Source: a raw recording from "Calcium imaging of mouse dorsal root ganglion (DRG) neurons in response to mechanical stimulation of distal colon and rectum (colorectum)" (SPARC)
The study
The authors remove the colorectum with its spinal nerves and dorsal root ganglia (DRG, T12 to S1) still attached, keep them in warm Krebs solution, and image whole ganglia while stimulating the colorectum mechanically (distension, mucosal shear) and then chemically. The aim is to characterise the sensitivity of colorectal afferents and map their cell bodies.

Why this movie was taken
It is one of many recordings across ganglia, focal layers and stimuli. It shows the S1 DRG of a male mouse, 14.5 weeks, saline group. VGLUT2 sensory neurons express GCaMP6f (brighter when calcium rises); only a small share of a ganglion's neurons serve the colon. The stimulus, read from the file name, is probably graded distension (15 to 60 mmHg); onset times are not recorded. Widefield. Top: fluorescence, reduced in size. Bottom: same field, aligned, each spot's rise over baseline relative to its surroundings (black none, white 6%), lightly smoothed; it hides field-wide changes, and movement, focus shifts or debris can light it up. 172 frames over 39.9 s, one in 14 kept, so brief events may be missed. Scale not recorded.

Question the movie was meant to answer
Do any neurons in this ganglion change their calcium signal during the recording, and if so which, when and for how long?

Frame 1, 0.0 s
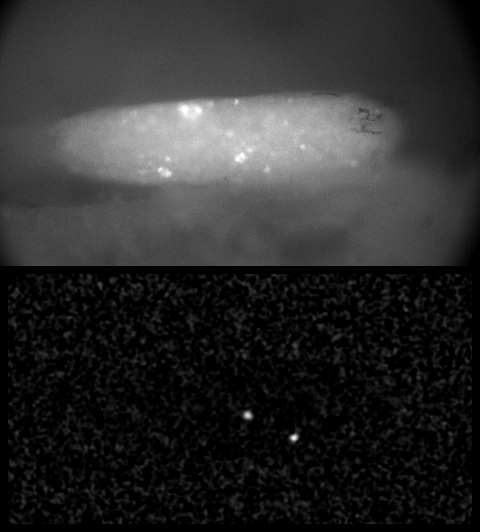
The S1 dorsal root ganglion holds the cell bodies of sensory neurons, each sending one axon branch to the periphery and another to the spinal cord. The few that serve the colorectum are known from other work to transduce wall stretch at their endings, probably through mechanosensitive cation channels, and to fire spikes towards the cord. Spikes that invade the soma open voltage-gated calcium channels, and GCaMP6f reports the calcium that enters. Graded distension, if that is the stimulus, would test which neurons respond and at what pressure.

Most of the ganglion is quiet relative to baseline, but two cell-sized spots are already raised. The one beside the bright mid-ganglion cluster lies close to a small bright cell and fits a neuron with raised calcium, from spontaneous firing or a stimulus already under way. The other, nearer the adjacent margin, coincides with no soma: the fluorescence there is no brighter than its surroundings. Because the map compares each place with its own baseline over the recording, a place shaded at other times would look raised too, so this spot cannot yet be called a neuron.

The brightest somata, by contrast, are dark in the rise map. Their brightness probably reflects high GCaMP6f expression, persistently high calcium or autofluorescence, and is not evidence of a response.

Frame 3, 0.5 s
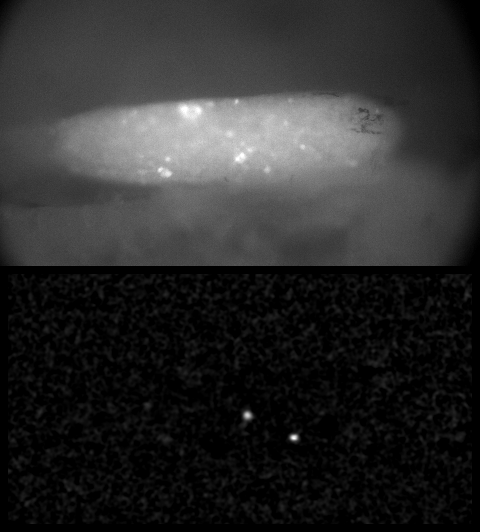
The neuron beside the mid-ganglion cluster holds its calcium above baseline, with no clear rise or fall over this half second, so a one-frame fluctuation is unlikely. Continued firing is the likelier reading, although it is not established. In a similar whole-ganglion preparation, GCaMP6f in colorectal DRG somata resolved single spikes at up to about four per second (PMC6513768), so the signal from one brief burst should sag visibly within a second or so unless the load is large enough to slow the pumps and mitochondria that clear it.

The marginal spot is equally steady, but still has no soma behind it. A faint spot toward the tapered end barely exceeds the flicker and may be noise. The activity therefore remains confined to one convincing cell, which would suit a sparse subset of afferents, but without a stimulus time it cannot be called colorectal. A decay within the next few seconds would favour a burst that is ending, whereas a lasting plateau would favour sustained firing.

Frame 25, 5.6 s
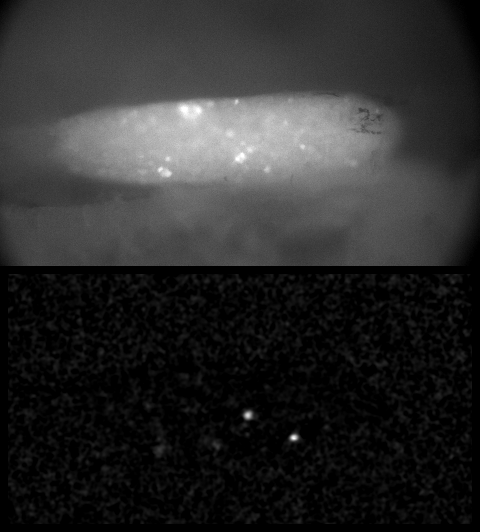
The neuron beside the mid-ganglion cluster clears its calcium and then takes in a fresh load, so its activity is episodic. Its signal holds until about 1.2 s, is faint by 2.1 s and almost lost by 2.8 s. It starts to return at 3.3 s, is at least as strong as before by 4.0 s, and has dimmed slightly by 5.6 s. A fall over about a second and a half followed by a rise within one second fits a burst of spikes opening calcium channels, with slower removal by pumps and mitochondria afterwards. The whole ganglion jolts slightly at about 3.7 s, close to this reload, so a gut stimulus tugging on the tissue may have begun. Intermittent spontaneous firing remains possible.

A faint, cell-sized spot toward the tapered end rises at 4.4 s and lasts about a second, perhaps a second neuron weakly activated. A broad faint patch near the lower margin also begins at about 5 s.

The marginal spot stays raised without changing, while a dark fleck drifts steadily toward it across the ganglion. It behaves like unshaded tissue rather than a firing cell.

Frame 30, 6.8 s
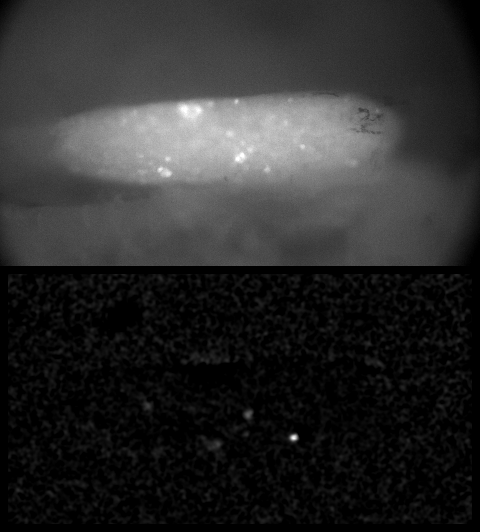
The neuron beside the mid-ganglion cluster is clearing its second calcium load. Its signal falls steadily from 5.6 s and is less than half as strong by 6.8 s, a decline over about a second with no new rise. That suits a burst that has ended or slowed, leaving pumps and mitochondria to remove calcium.

A faint, cell-sized spot toward the tapered end returns at about 6.1 s and persists to 6.8 s. It lies in the same place as the spot seen from 4.4 to 5.4 s, so it is probably one neuron activated weakly twice, by a few spikes each time. The broader patch near the lower margin lasts through this interval, perhaps as an out-of-focus soma. It needs more caution, because a paired bright and dark band along the opposite ganglion edge from 6.1 s points to slight tissue movement.

The marginal spot stays at full strength while the dark fleck moves closer to it, which still says nothing about firing.

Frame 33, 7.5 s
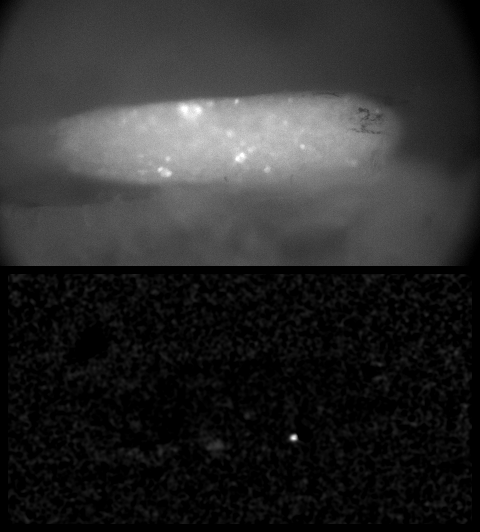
The neuron beside the mid-ganglion cluster has nearly finished clearing its second calcium load: its signal keeps falling from 6.8 s and is barely above the flicker by 7.5 s. The raised period lasted about four seconds, and the roughly two-second fall resembles the first. That similarity suits one soma's pumps and mitochondria removing calcium after two separate bursts, though tapering spike rates could look the same.

The faint spot toward the tapered end is gone by 7.2 s. Its two brief appearances in one place still favour a weakly activated neuron. A different weak patch appears close by at 7.2 s and is already fading at 7.5 s; it is cell-sized, but too brief and dim to assign.

The broad patch near the lower margin persists. It may be an out-of-focus soma, but the tissue is still moving: the band along the opposite edge fades by 7.2 s and a weak one appears along the lower edge by 7.5 s. The marginal spot is unchanged, with the dark fleck now close beside it.

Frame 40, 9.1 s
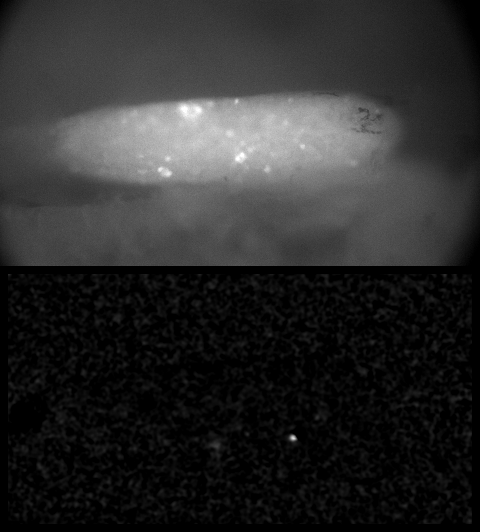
The neuron beside the mid-ganglion cluster has finished clearing its second calcium load. The last trace of its signal is lost in the flicker after 7.5 s and does not return by 9.1 s. Its pause has now lasted longer than the brief gap between its first two raised periods, so a regular rhythm is not evident.

The marginal spot begins to dim and lose its round outline just as the dark fleck reaches its edge. Its fluorescence was never above its surroundings, so this is tissue being shaded by drifting material, and the spot's raised signal is better read as the unshaded state than as nine seconds of firing.

The broad patch near the lower margin strengthens a little to about 8.6 s even as the nearby edge band fades, which favours a dim, out-of-focus soma over edge movement, though neither is certain. No other neuron clearly joins in; a weak speck near the tip at 7.7 to 7.9 s barely exceeds the flicker.

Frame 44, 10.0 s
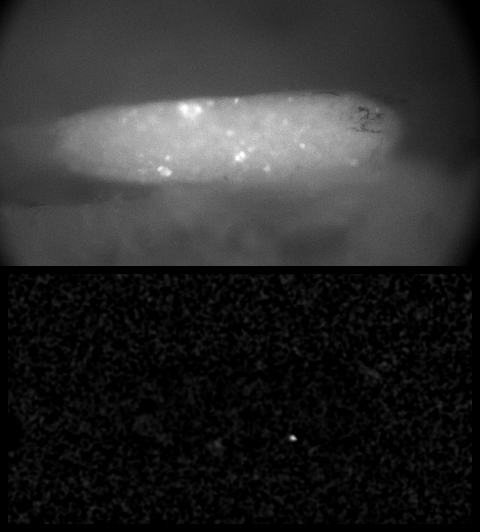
No neuron holds clearly raised calcium at this point. The neuron beside the mid-ganglion cluster stays at baseline, and its silence since 7.5 s now exceeds its earlier pause. Two similar bursts therefore do not extend into a regular rhythm.

The marginal spot shrinks and tapers as the dark fleck slides over it. A soma losing calcium should dim without changing outline, so this shape change is shading by debris rather than easing of firing.

The broad patch near the lower margin weakens but persists without a nearby edge band, so a dim, out-of-focus soma remains possible. At 10.0 s the whole ganglion jolts and largely settles back within one frame, which also explains a streak near its opposite edge. Because the ganglion is still tied to the gut by its nerve, such a jolt could mark a mechanical step at the colorectum, though it could also be a disturbance of the dish.

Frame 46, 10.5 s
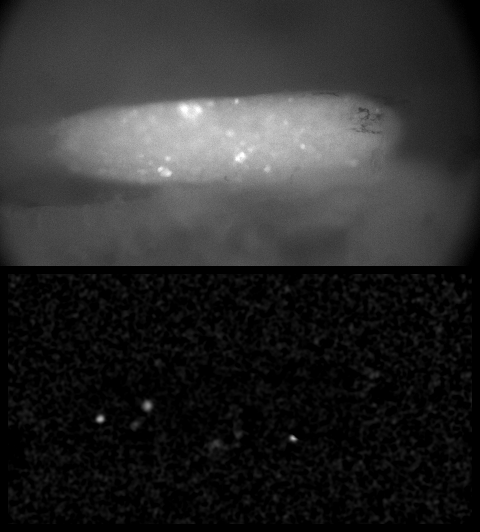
Two neurons toward the tapered end of the ganglion take in calcium almost together, the first strong recruitment of new cells in this recording. Both are at baseline at 10.0 s. At 10.3 s one is faint and the other barely visible, and by 10.5 s both are compact, round and well above the flicker. A rise within half a second fits spike bursts opening somatic calcium channels. They start within about 0.3 s of the jolt that moved the ganglion at 10.0 s, so a shared input is likely, probably a distension step exciting endings in the gut wall. The tissue has largely settled by the time they rise, so movement alone does not explain them.

The neuron farther from the tip lies where the faint spot appeared at 4.4 and 6.1 s, so the same cell probably fired weakly earlier. A fainter, elongated patch next to the pair appears at 10.3 s, at the place of the weak patch at 7.2 s, and could be another soma firing only a few spikes. The marginal site is shaded further by the dark fleck. The neuron beside the mid-ganglion cluster does not clearly reactivate; a weak streak near that cluster is too dim to assign.

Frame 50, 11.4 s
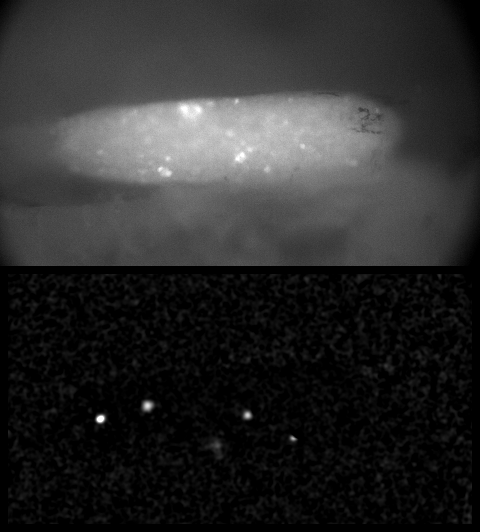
Three neurons now share a wave of calcium entry. The two recruited toward the tapered end near 10.3 s have kept loading. The one nearer the tip reaches the top of the display range by about 11.0 s, hiding any further rise, and its soma now stands out in the fluorescence itself. Its partner levels off over the same time, so both are probably still firing.

A soma beside the mid-ganglion cluster joins at about 11.0 s and strengthens to 11.4 s. Its place matches the episodic neuron, so this is its third burst, after some 3.5 s of silence. It lags the ganglion's jolt by nearly one second and the other two cells by roughly half a second, which could reflect a different receptive field or a higher threshold under the same distension. Its previous reload also came close to a jolt, at 3.7 s, so a mechanical drive is plausible for both.

The elongated patch fades by 11.0 s; half a second is short, but enough for a soma that fires a few spikes. The marginal site goes on darkening under the drifting fleck and carries no sign of a neuron.

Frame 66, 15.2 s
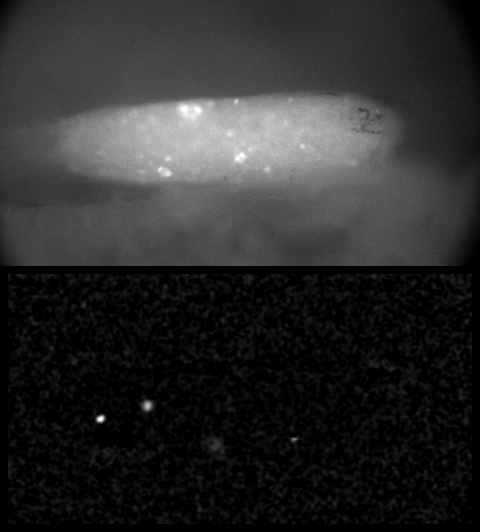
The recruited neurons now differ in how long they respond. The two toward the tapered end keep their calcium raised for about five seconds, with only a mild decline: the one nearer the tip is still close to the display limit, but its soma stands out less in the fluorescence by 15.2 s. Continued firing at a falling rate fits, as a slowly adapting afferent would show during held distension; slow calcium clearance could contribute.

The episodic neuron beside the mid-ganglion cluster instead completes its third raised period in two parts. It peaks near 11.9 s and falls to less than half by 12.8 s, then takes in a second, smaller load that peaks at about 13.3 s, before it is faint at 14.0 s and lost by 14.5 s. Two short bursts within about three seconds suit a phasic response to the onset of a stimulus with a later cluster of spikes, or its own intermittent firing.

The marginal source narrows to a dim sliver where the dark fleck has come to rest against another dark mark. Its earlier brightness was unshaded tissue, not a firing neuron.

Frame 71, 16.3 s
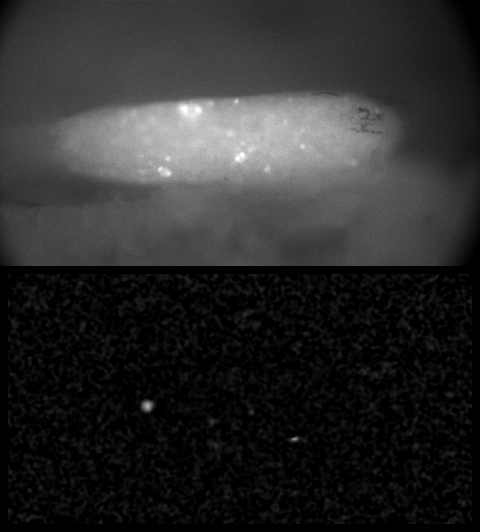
The neuron nearer the tip stops responding abruptly, while its partner keeps its calcium raised. The tip neuron falls from near the display limit to roughly half by 15.4 s and a third by 15.6 s, and is lost in the flicker by 16.3 s. The partner stays fixed and barely changes, so a general focus shift is unlikely. A soma that clears calcium this fast could not have held its plateau for some five seconds after a single burst, so it probably kept firing until about 15 s, then stopped or slowed sharply.

The plateau's length is suggestive. In published work with the same kind of preparation, distension was given as 5 s steps (PMC6513768), and here the tip neuron falls about 5 s after the jolt at 10.0 s, as the ganglion eases back slightly. The end of a distension step therefore fits better than adaptation, though the pressure is not recorded. The partner must then fire on after the step or clear calcium more slowly.

The episodic neuron shows no clear new burst. The marginal sliver brightens and lengthens without becoming round, as the lodged debris would show if it shifted slightly.

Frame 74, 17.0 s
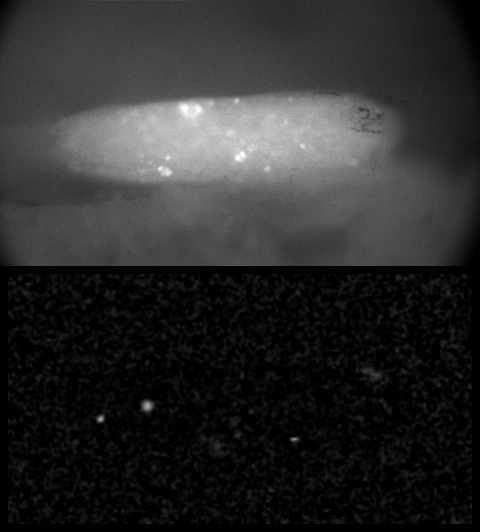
The neuron nearer the tip takes in calcium again. Lost in the flicker at 16.3 s, it is barely visible at 16.6 s, distinct at 16.8 s and compact and brighter at 17.0 s. That rise fits renewed spiking reopening calcium channels, though it is still weaker than the earlier plateau.

The whole ganglion moves by a small fraction of a soma's width at 16.4 to 16.6 s and stays displaced, about 6.5 s after the jolt at 10.0 s. The tip neuron reloads within about half a second of that shift, so a new and probably stronger distension step is the likeliest cause. Its rise keeps growing after the tissue has settled, so displacement alone does not explain it. The partner stays raised with no matching step; it may already be near its ceiling, still unloading the previous step, or insensitive to this change.

The episodic neuron shows no clear burst yet. A diffuse patch grows over the dark marks at the blunt end at the same moment as the shift, which marks it as movement rather than neuronal activity. The marginal sliver is debris.

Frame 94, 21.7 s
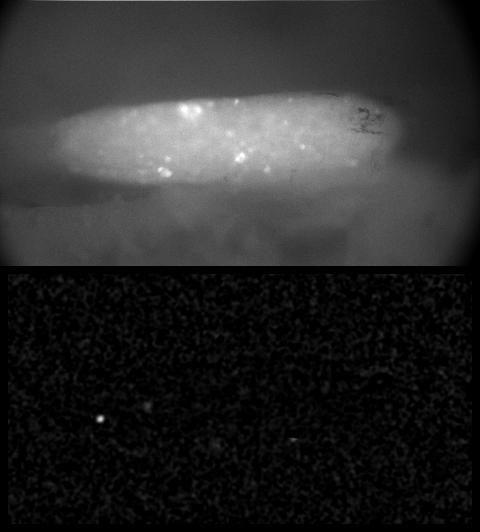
The two neurons toward the tapered end now diverge. The one nearer the tip builds a second full calcium load, brightening from 17.0 s to near the display limit by about 18 s. It dips at 20.1 s, recovers by 21.0 s and falls again by 21.7 s. Such fluctuation suits spike bouts separated by rapid calcium removal. Its final fall coincides with the ganglion sliding back at about 21.4 s, after being displaced for five seconds, so the end of a distension step is the likeliest reason.

Its partner instead fades gradually from 17.0 s and is only faintly raised by 21.7 s, over eleven seconds after its onset. Tapering firing could explain that decline, as could slower clearance in this soma. It does not reload with this step, so the two cells probably differ in how they encode or adapt to the same stimulus.

The episodic neuron beside the mid-ganglion cluster shows a fourth, weaker load, visible from 17.3 s and lost by 19.4 s, probably from fewer spikes. Like its third, it follows the displacement by under a second and ends long before the step does. The blunt-end patch vanishes as the tissue slides back.

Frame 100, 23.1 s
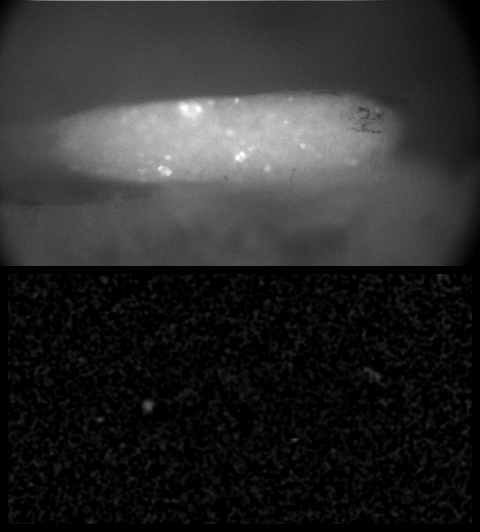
The tip neuron clears most of its second load after the ganglion has slid back. It falls to roughly half by 22.2 s and is only a faint trace from 22.4 s on, a drop about as quick as the one after 15.2 s. That repeat supports firing held up by the stimulus, with fast calcium removal in this soma once it ends.

The partner stays faint until about 22.6 s, then strengthens slightly by 23.1 s. The change is small, and the ganglion begins to shift again at 22.9 to 23.1 s, so a real but low-rate return of firing cannot be told from movement here. It is much weaker than the first rise near 10.3 s.

This new shift comes about 6.5 s after the one at 16.5 s, the same spacing as before, so another distension step may be starting. The blunt-end patch, which follows displacement, returns with it. The episodic neuron is still quiet.

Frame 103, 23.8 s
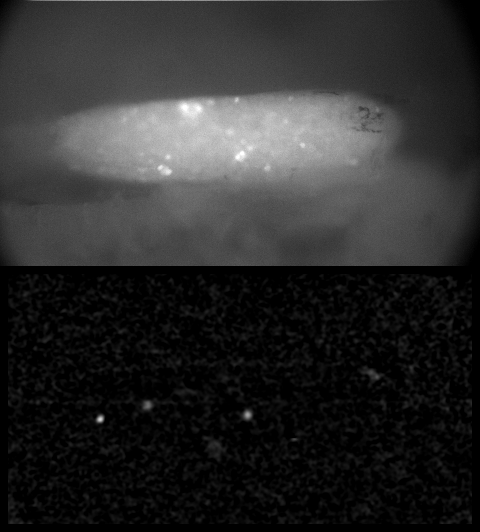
Two neurons reload almost together: the one nearer the tip takes in calcium for a third time, and the episodic neuron beside the mid-ganglion cluster for a fifth raised period. The tip cell strengthens from a faint trace at 23.1 s to about two-thirds of the display range by 23.8 s. The episodic soma is absent at 23.3 s, faint at 23.6 s and compact and bright by 23.8 s. Rises this quick fit fresh spike bursts opening calcium channels.

Both follow the largest shift of the ganglion so far, which begins at about 23.0 s and is then held. The episodic cell also lagged the tip cell after the shifts at 10.0 and 16.5 s, so a shared mechanical input, probably a stronger distension step, is now well supported, with the episodic cell consistently the later of the two. Its first raised period came before any shift, so it probably has some spontaneous activity or was still clearing an earlier load.

The partner rises only slightly, so not all three cells are driven alike. A broad, faint patch near the lower margin appears by 23.6 s, perhaps an out-of-focus soma, though movement could cause it.

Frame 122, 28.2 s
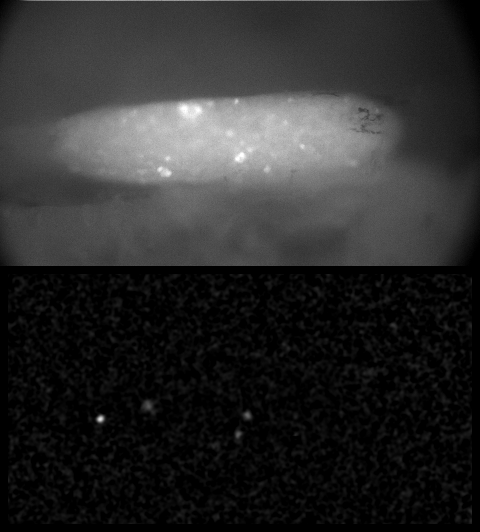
A further neuron, lying between the tip neuron and its partner, responds strongly for the first time. It is absent at 23.8 s, compact by 24.5 s and strongest near 25.0 s, falls to a faint trace by 26.6 s, then takes in a second, smaller load at about 27.1 s and is lost by 27.8 s. Two short bursts fit. It lies where weak, brief patches appeared at 7.2 and 10.5 s, so it may fire a few spikes to weaker input. Its strong response during the largest displacement would suit a higher threshold.

The cells again differ in how long they respond. The episodic neuron reaches its strongest load at about 24.5 to 26.1 s, then falls but is still faintly raised at 28.2 s. The tip neuron stays high until 28.0 s and has begun to fall at 28.2 s, just as the ganglion slides back after about five seconds. The partner stays weakly raised, with a small rise near 25.9 s.

A small spot next to the mid-ganglion cluster appears at 26.8 s, peaks near 27.1 s and again by 28.2 s, and is cell-sized. The first rise comes while the tissue is still, so it is probably another neuron activating, though the return movement blurs the second. The broad lower patch fades by 26.1 s and remains unexplained.

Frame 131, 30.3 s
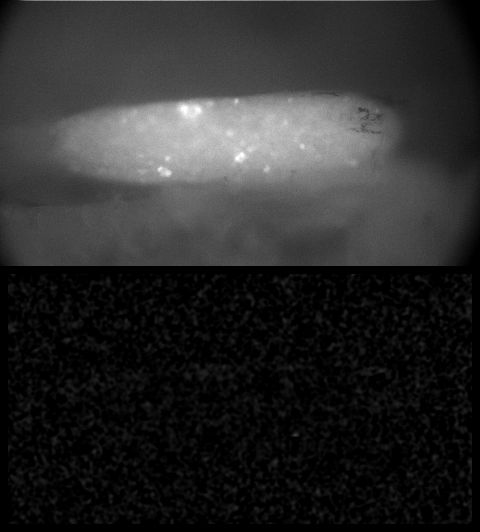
All the responding neurons fall to baseline or very near it within about two seconds of the ganglion sliding back at 28.0 s. The tip neuron clears fastest: still bright at 28.5 s, faint by 28.9 s and almost lost by 29.4 s, another steep fall like those after 15.2 and 21.7 s. Its partner and the episodic neuron decline together more slowly: both are faint at 29.6 s, and at 30.3 s the episodic cell is lost while the partner leaves only a trace at the edge of the flicker. The episodic cell's fifth raised period therefore lasted about six seconds.

Known somata stay in focus and the cells fade at different rates, so a focus shift is an unlikely cause. Spiking probably stopped or slowed in all of them as the stimulus ended, with pumps and mitochondria then removing calcium. The end of a distension step fits this well, because the tip neuron fell in the same way after each of the earlier held displacements.

The small spot beside the cluster fades with them and is lost by 29.4 s, after about two and a half seconds, which suits a weakly activated neuron.

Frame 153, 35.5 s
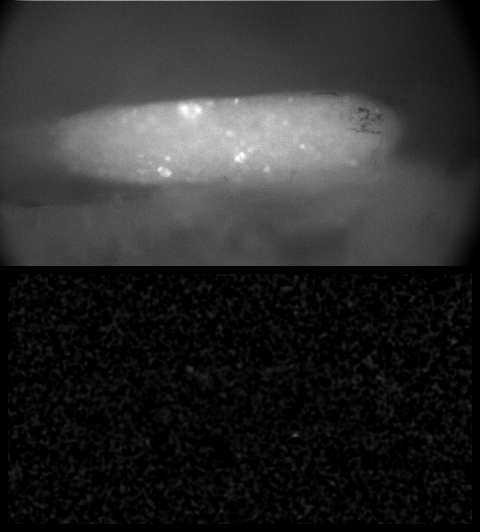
The responding neurons stay at baseline for about five seconds, the longest shared silence so far. Apart from a last trace in the partner until about 31 s, the tip neuron, its partner, the cell between them and the episodic neuron show nothing above the flicker from 30.3 to 35.5 s. Their earlier loads mostly lasted two seconds or more, so a comparable burst should have shown, although a few isolated spikes could go unseen.

The ganglion also stays still: no new shift follows the last one, which ended at 28.0 s. Silence and stillness together support the view that the tip neuron's three loads were responses to separate mechanical steps of about five seconds each, 6.5 s apart, rather than to one 20 s stimulus. Its silence before 10.0 s would then mean that a first, weaker step near 3.7 s was below its threshold. The episodic neuron reloaded around every one of these movements but was also raised before the first, so it may have spontaneous activity or another input as well.

The marginal sliver persists while every neuron is silent, beside the settled dark mark, as debris would. A faint speck at the bright cluster near the upper edge from about 33.4 s is too weak to call a response.

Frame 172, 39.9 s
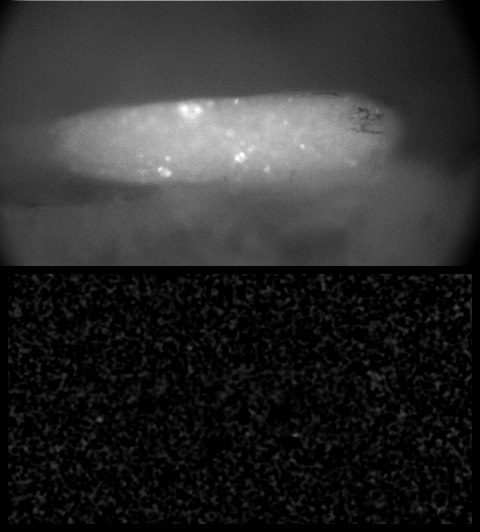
The tip neuron takes in a small calcium load, ending a shared silence of almost ten seconds. Its spot lies exactly where the earlier loads did. It is barely visible at 38.5 s, compact by 39.2 s, strongest near 39.4 s at less than half its earlier strength, and weaker by 39.9 s, which fits a few spikes and quick calcium removal, although stronger flicker in the last frame blurs the decline. No jolt or held shift of the ganglion accompanies this load, unlike the earlier three, so it is probably spontaneous or an after-discharge rather than a response to another distension step.

The episodic neuron stays at baseline. A faint spot at 37.8 s lies beside it rather than on it and does not last. The partner also stays quiet.

The blunt-end patch changes shape over the dark marks, as movement would produce, and the debris at the margin persists. The recording ends with four neurons having responded clearly and a fifth probably. Their timing against the ganglion's stepped movements makes colorectal input likely, but without a pressure record it is not confirmed.

